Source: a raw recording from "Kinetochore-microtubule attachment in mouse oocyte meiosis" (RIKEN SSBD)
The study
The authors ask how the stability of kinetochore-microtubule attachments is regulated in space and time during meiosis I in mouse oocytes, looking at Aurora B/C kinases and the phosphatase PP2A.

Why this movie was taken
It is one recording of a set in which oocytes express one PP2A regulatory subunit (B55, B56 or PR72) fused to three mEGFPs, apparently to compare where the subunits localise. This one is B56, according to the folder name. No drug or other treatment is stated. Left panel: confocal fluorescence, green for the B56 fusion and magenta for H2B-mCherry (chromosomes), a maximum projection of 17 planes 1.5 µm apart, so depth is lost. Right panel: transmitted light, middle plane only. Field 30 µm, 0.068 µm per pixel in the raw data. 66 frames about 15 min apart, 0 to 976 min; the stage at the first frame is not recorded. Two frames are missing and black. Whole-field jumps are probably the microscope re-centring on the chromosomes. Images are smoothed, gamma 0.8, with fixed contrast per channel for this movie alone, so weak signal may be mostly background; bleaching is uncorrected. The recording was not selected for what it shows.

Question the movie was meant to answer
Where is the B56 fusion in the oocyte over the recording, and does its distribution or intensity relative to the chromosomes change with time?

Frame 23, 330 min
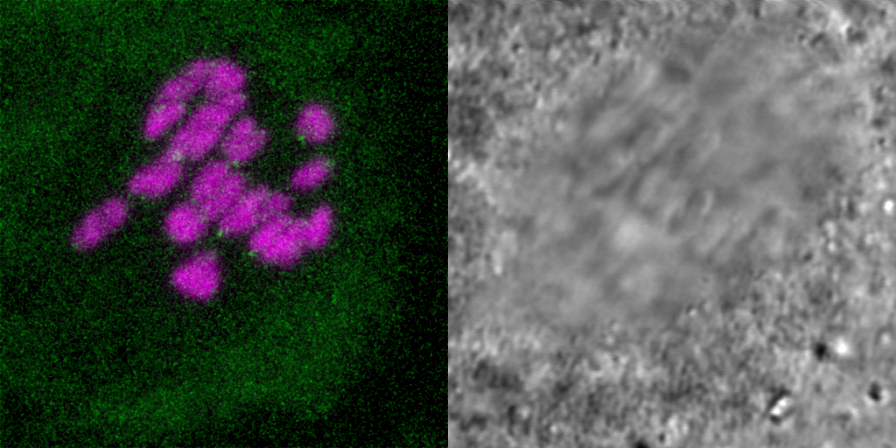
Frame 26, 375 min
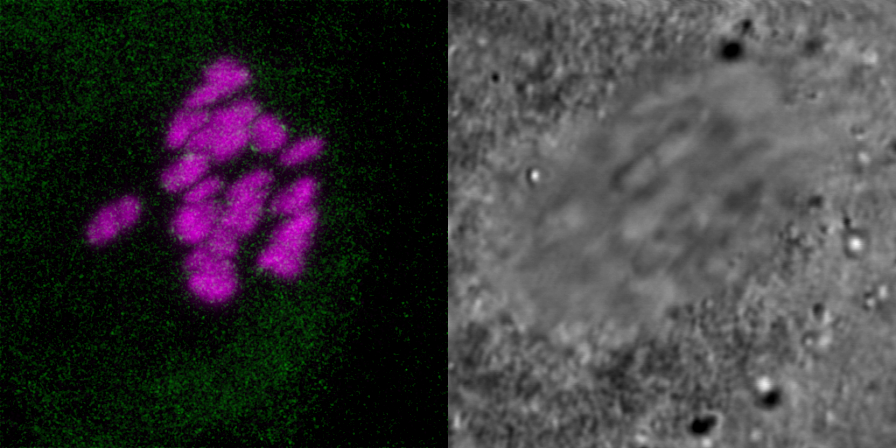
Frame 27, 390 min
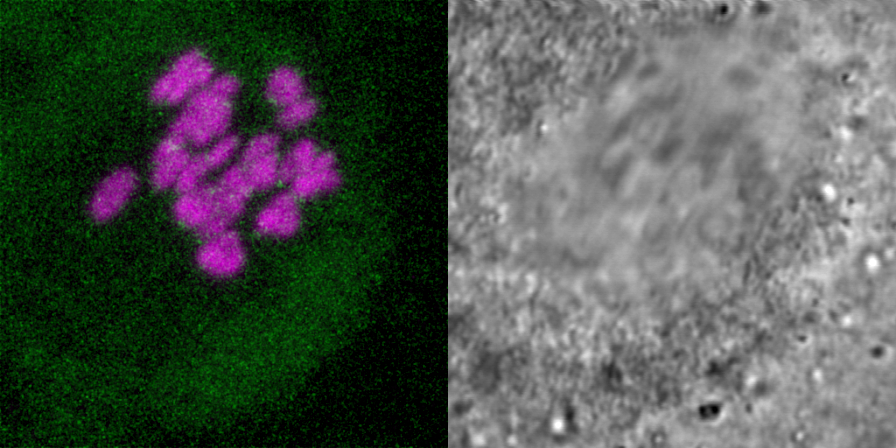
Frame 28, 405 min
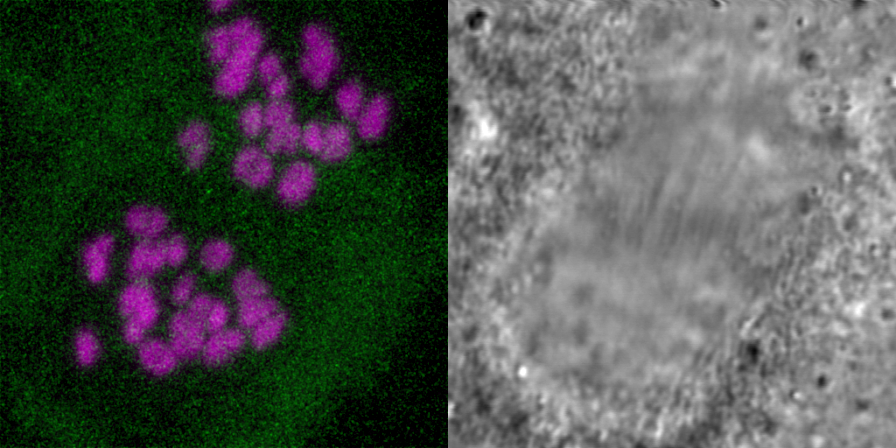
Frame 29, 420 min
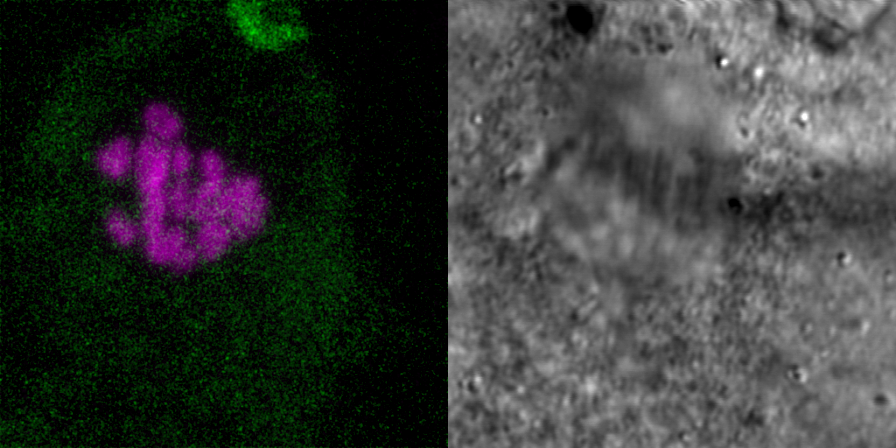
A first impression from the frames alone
The oocyte separates homologues although a bivalent stays displaced toward one pole until the last frame before anaphase. A rod parallel to the others lies poleward of the group at 375 and 390 min, in line with an outlying position occupied at 330-360 min, and the rest remain staggered. At 405 min two sets lie about 15 µm apart, each loosely spread, with a separate body on the midzone side of one set. The oocyte checkpoint is known to tolerate some misaligned chromosomes. If the displaced bivalent had both kinetochores attached toward one pole, its homologues could segregate together (inference). Rapid alignment inside the 15 min gap is not excluded.

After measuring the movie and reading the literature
Off-centre chromosome pair just before egg division
In one of six mouse egg cells viewed, a chromosome pair sat apart from the others in the last image before division; 15 minutes later one matching outlying body lay in each half, as if the pair had split normally, though depth was not recorded and the pair could not be followed through the gap.

Three tests that would settle this case are missing. There is no z-stack, no frame between 390 and 405 min, and the dyads retained afterwards overlap too much to count 20. A test of whether the two whole anaphase sets are copies of each other also failed to beat mirrored controls.

What is seen, in one oocyte, is a rod apart from the other bivalents just before homologue separation. At 375 and 390 min it is 4.7 µm long, carries about 6% of the H2B signal and so is about one bivalent, and lies 8.5 µm from the centre of the rest. It was on the same side at 330 min and touched a neighbour at 345-360 min. By 405 min the homologues are 15 µm apart.

Whether it was truly off the equator is inferred. The image is a maximum projection of an oblique spindle, and projection could have produced much of the displacement. At 45° of tilt and plausible plate radii 3.0-4.9 µm would remain along the spindle axis, but a larger plate seen at 65° would leave under 2 µm. Of three other oocytes seen from the side, none has such an isolated body in its last frame before anaphase; two more cannot be judged. Isolated bodies do occur earlier in L3 and L13, and in the broad plate of L12, and the rod is not extreme in distance.

The reader's suggestion that both homologues went to one pole is not favoured. At 405 min each of the two sets has one detached body, at offsets only 0.70 µm apart and on the rod's side. They are separated by 15.7 µm along 62.1°, almost the same as the sets, 15.0 µm along 61.6°. A random angle would match so well in 2.3% of cases. The simplest reading is that these are the rod's homologues, one per pole, though identity is not tracked. H2B signal is balanced, with a ratio of 0.98-0.99, where 19:21 would give 0.90; clipping and projection limit this. About 1.5 µm of the axial offset was lost on the way, so some late alignment is possible.

Nearest in print is PMC3898714, which states that meiosis I tolerates misaligned bivalents; 3D tracking found 0 of 167 young oocytes missegregating (PMC4507009). The source paper's full text was not available; its abstract does not mention such an event. This is probably one ordinary instance of a known behaviour. Attachment, checkpoint state and any effect of the B56 fusion are untested.

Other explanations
1. Mostly projection: a rim bivalent of an essentially aligned, tilted plate (about 22%). For: the spindle is tilted; bodies reach 8.5 µm in other oocytes; the same offset in both daughter sets is what a rim bivalent gives; at high tilt and large radius the residual is under 2 µm. Against: near end-on tilt is hard to reconcile with long parallel rods and the elongated spindle outline.
2. Both homologues to one pole, the reader's inference (about 5%). For: poleward projected position; the 20-dyad test failed to be informative. Against: one matched outlier in each set and balanced intensities.
3. Alignment inside the 15 min gap, before anaphase (about 8%). For: unsampled; the outliers' midpoint is at -5.6 µm along the axis against -7.1 µm for the rod at 390 min, so 1.5 µm of the offset may have been lost. Against: most of the offset is still there.
4. The outliers are unrelated to the rod: not excluded, since identity was not tracked; chance match 2.3% under a simple angular null.

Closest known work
PMC3898714 (opened, passages), the nearest: states that the first meiotic division is unaffected by rare achiasmatic chromosomes or misaligned bivalents, citing work including Gui and Homer 2012, Sebestova et al. 2012 and 'Timing of APC activation ... not by bivalent alignment or tension' (cited papers not opened). Same: anaphase I with an apparently misaligned bivalent. Differs: one oocyte expressing tagged B56, with the probable positions of both homologues afterwards. Nothing of principle is left as new.
PMC5733479 (opened, passages): review, the oocyte checkpoint is leaky, same citations.
PMC4507009 (opened, passages): 3D kinetochore tracking; 0 of 167 young and 20 of 275 aged oocytes missegregated. Makes co-segregation improbable if these females were young (age not stated here).
PMC3220673 (opened, passages): title claims that a single bivalent efficiently inhibits division, arguing for a robust checkpoint; concerns checkpoint signalling, not position.
PMC7363986 (opened, passages): summarises the source paper; vitrified oocytes.

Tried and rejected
Dyad count at 496-556 min: overlap prevents an exact number. Whole-set cross-correlation: translated copy 0.769; a mirrored and rotated set reached 0.793, so it came out against the copy argument. Watershed merged neighbours. Distance comparison: the rod is not extreme. Isolation comparison: isolated bodies also occur earlier in L3 and L13 and in L12. The leftmost-component rule picked a wrong body at frame 24 and the main mass at frame 23; both values discarded. Rod brightness, 0.81-0.83 of the rest, was not used as depth, since overlap raises the rest. The first version of this report put the best explanation at 75%; lowered after the tilt table and isolation comparison.

